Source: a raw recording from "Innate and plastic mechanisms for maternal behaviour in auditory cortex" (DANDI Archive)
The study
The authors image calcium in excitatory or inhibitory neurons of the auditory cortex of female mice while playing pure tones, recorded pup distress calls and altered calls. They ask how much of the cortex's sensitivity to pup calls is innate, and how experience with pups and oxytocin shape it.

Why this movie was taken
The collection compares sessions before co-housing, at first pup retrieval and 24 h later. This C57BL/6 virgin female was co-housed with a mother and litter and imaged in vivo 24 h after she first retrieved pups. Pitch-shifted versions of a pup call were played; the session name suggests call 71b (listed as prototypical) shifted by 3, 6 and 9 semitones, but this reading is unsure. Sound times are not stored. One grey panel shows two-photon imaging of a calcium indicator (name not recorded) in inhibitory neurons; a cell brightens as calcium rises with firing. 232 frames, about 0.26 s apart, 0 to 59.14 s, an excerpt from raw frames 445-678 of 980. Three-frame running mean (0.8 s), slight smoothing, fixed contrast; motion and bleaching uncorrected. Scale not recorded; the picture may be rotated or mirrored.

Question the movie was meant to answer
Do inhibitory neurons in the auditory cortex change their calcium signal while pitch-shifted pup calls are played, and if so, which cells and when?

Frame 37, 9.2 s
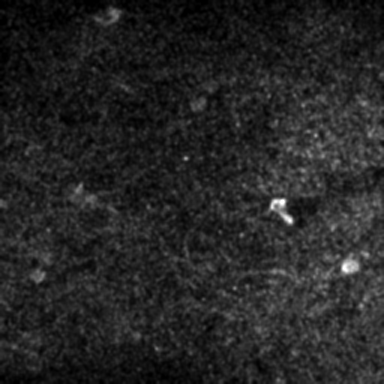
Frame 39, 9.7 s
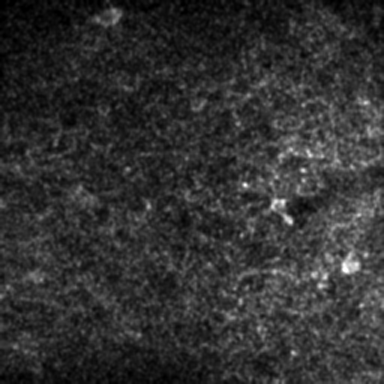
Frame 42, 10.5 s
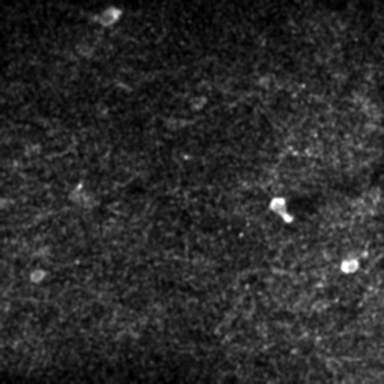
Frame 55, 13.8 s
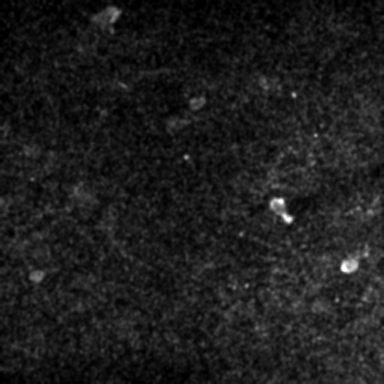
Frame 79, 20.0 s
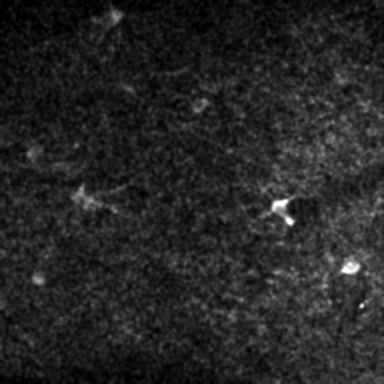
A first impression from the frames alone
Activity may repeat every 30.6 s, as if six sound slots were cycled. Seen: events in the first half have partners about 30.5-30.7 s later. The large neuropil burst at 9.7-10.0 s pairs with 40.5 s. The beaded arc beyond the lobed cell at 14.8-15.9 s pairs with 45.1-46.4 s. The neuropil rise at 20.2 s pairs with 50.9 s. The compact soma filling at about 25 s pairs with about 56 s, and opposite-edge soma rises at 11, 21 and 26.5 s pair with 41.7, 51.7 and 57 s. Inference: six beats of 5.1 s would give this lag, and shifts of plus and minus 3, 6 and 9 semitones would make six stimuli. If so, which beats carry bursts reflects sound identity rather than chance or arousal. Against it: the 35 s rise on the opposite side has no clear partner near 5 s, the curved fibre is absent at 20 s, tissue moved at 20 s, and one cycle pair was picked after the fact.

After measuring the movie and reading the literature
Cortical responses repeat with a six-beat sound cycle
In five recordings from three mice hearing pitch-shifted pup calls, brightening of inhibitory-neuron processes in auditory cortex was largest at the same place in a six-beat, 30.7-second cycle (9 of 10 showings of that place), so the big flares most likely follow a fixed playlist, although the sound list itself is not available.

The deciding test, comparison with the stimulus list, could not be run: no sound times are deposited and only one-minute clips are available. What follows is timing evidence.

The first reader guessed from one clip that activity repeats every 30.6 s. In the pixels the whole field brightens on a 5.12 s beat, mostly as a mesh of fine neurites. Field-mean autocorrelation peaks at 120 frames, 30.72 s (0.82, against at most 0.52 at one to five beats). Eleven beats in one clip are weak evidence (p = 0.026), and without the strongest beat the main movie alone is not significant (p = 0.19).

The other recordings carry the argument. Each clip's place in its raw file is known, so beats can be numbered on one clock. In 5 of 5 pitch-shift recordings, from three mice, the strongest beat falls where the raw frame number divides by 120, and this slot is largest among its neighbours in 9 of 10 showings. A beat profile learned from other mice predicts each of the five recordings best at the unshifted alignment (r = 0.62-0.91). A pure-tone recording from the same mouse keeps the beat but lacks the repeat (0.07).

Several results cut the other way. One recording (NV41 after co-housing) has no within-clip repeat and supplies the tenth, failing showing. The second-ranked slot contradicts itself in 2 of 5 recordings. A second NV28 session has large off-beat bursts. Cell bodies repeat unevenly, the left soma negatively (-0.30), and automatic spots repeat convincingly in only 2 of 5 pitch recordings. The beaded arc recurs during two tissue shifts, so focus may reveal it. The beat at 35 s has no partner.

Could processing have made this? The running mean spans 3 or 5 frames and cannot create a 120-frame repeat or align different mice. Excerpting limits each clip to under two cycles, so a frozen non-looping list shared by all mice is not fully excluded. Contrast scaling is fixed per movie, and movement does not track brightness.

Seen: a common six-beat amplitude pattern locked to recording time in these five recordings. Inferred: that beats are sounds from a fixed list. Untested: that the six are plus and minus 3, 6 and 9 semitones (session name only), which sound is strong, and whether pitch, level, position or adaptation makes it so.

The source paper could not be opened, and its Methods may simply give the order. Nearest opened work, PMC11538960, already shows two-photon auditory-cortex responses to vocalizations. What remains is mainly practical: stimulus phase can be recovered for files deposited without it.

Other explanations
1. A frozen pseudo-random list, identical for all mice, in which strong sounds happen to fall six apart (about 6%): matches across mice cannot exclude it. Against it: 9 of 10 slot-0 showings at beats 24, 30 and 36, and residual similarity without slot 0.
2. Freshly randomised order with a chance match (about 1%): same absolute slot in 5 of 5 recordings and cross-mouse prediction in 5 of 5.
3. Arousal or spontaneous bursts (about 2% for the cycle): cannot lock three mice to one frame counter. They probably do occur, as in NV28's second session, whose largest bursts include off-beat ones near raw 673 and 714.
4. Motion, focus change or sound-evoked startle (about 2% for global bursts): brightness-displacement correlation is at most 0.15 in size in all six movies. Open for the beaded arc, and shift speed does repeat in the main movie (0.56).
5. Acquisition or light artefact (about 1%): bursts show textured neurites, not a uniform lift, and the tone file at the same beat lacks the repeat.
6. Fewer than six different sounds (silent slots, unshifted call, or sounds repeated within the list): a full repeat of six is supported, six distinct sounds are not shown.
7. Position, level or adaptation rather than pitch makes slot 0 strong: inseparable here because order is fixed.

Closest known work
Nearest opened paper: PMC11538960 (opened, passages). Same: two-photon calcium responses of mouse auditory cortex to vocalizations and tones. Differs: developing layer 2/3, neuropil subtracted rather than studied, no pitch-shift loop in the passages seen. Left as new: only that a six-beat stimulus-like cycle can be recovered from files deposited without sound times, in five recordings.
PMC8387235 (opened, passages): pup-call responses in auditory cortex by units and photometry during co-housing; tones there in pseudo-random order at 0.5-1 Hz; no such cycle seen.
PMC4641469 (opened, passages): adaptation and interneurons in auditory cortex; bears on the adaptation rival, different stimuli.
PMC13321355 (opened, passages): cites the source paper for call timing and excitation-inhibition balance; no pitch data seen.
PMC5128782 (abstract in search only): pup-call plasticity in mothers.
PMC7677212 (source; could not be opened): only its abstract via the record.

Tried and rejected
Frame-wise pattern autocorrelation over all frames is almost flat (0.056 in main; -0.044, -0.018 and -0.011 in NV28 second session, NV41 +24 h and NV41 baseline; 0.05 in NV25), so beat averages were used. Template-removed same-slot patterns are not significant in 2 of 5 (NV41 +24 h p = 0.56, NV41 baseline p = 0.066). ROI traces in a check were misplaced by about 26 px and redone in a check. A nine-beat tone cycle (lag 180 r = 0.86) rests on two beat pairs and is only suggestive. Beat windows were chosen after seeing traces; six variants agree. A check returned nothing and was rerun as a check. Recordings from one mouse are not independent (NV28 x2, NV41 x2), so p values pooled over recordings are optimistic; the cross-mouse prediction avoids this for the training set.

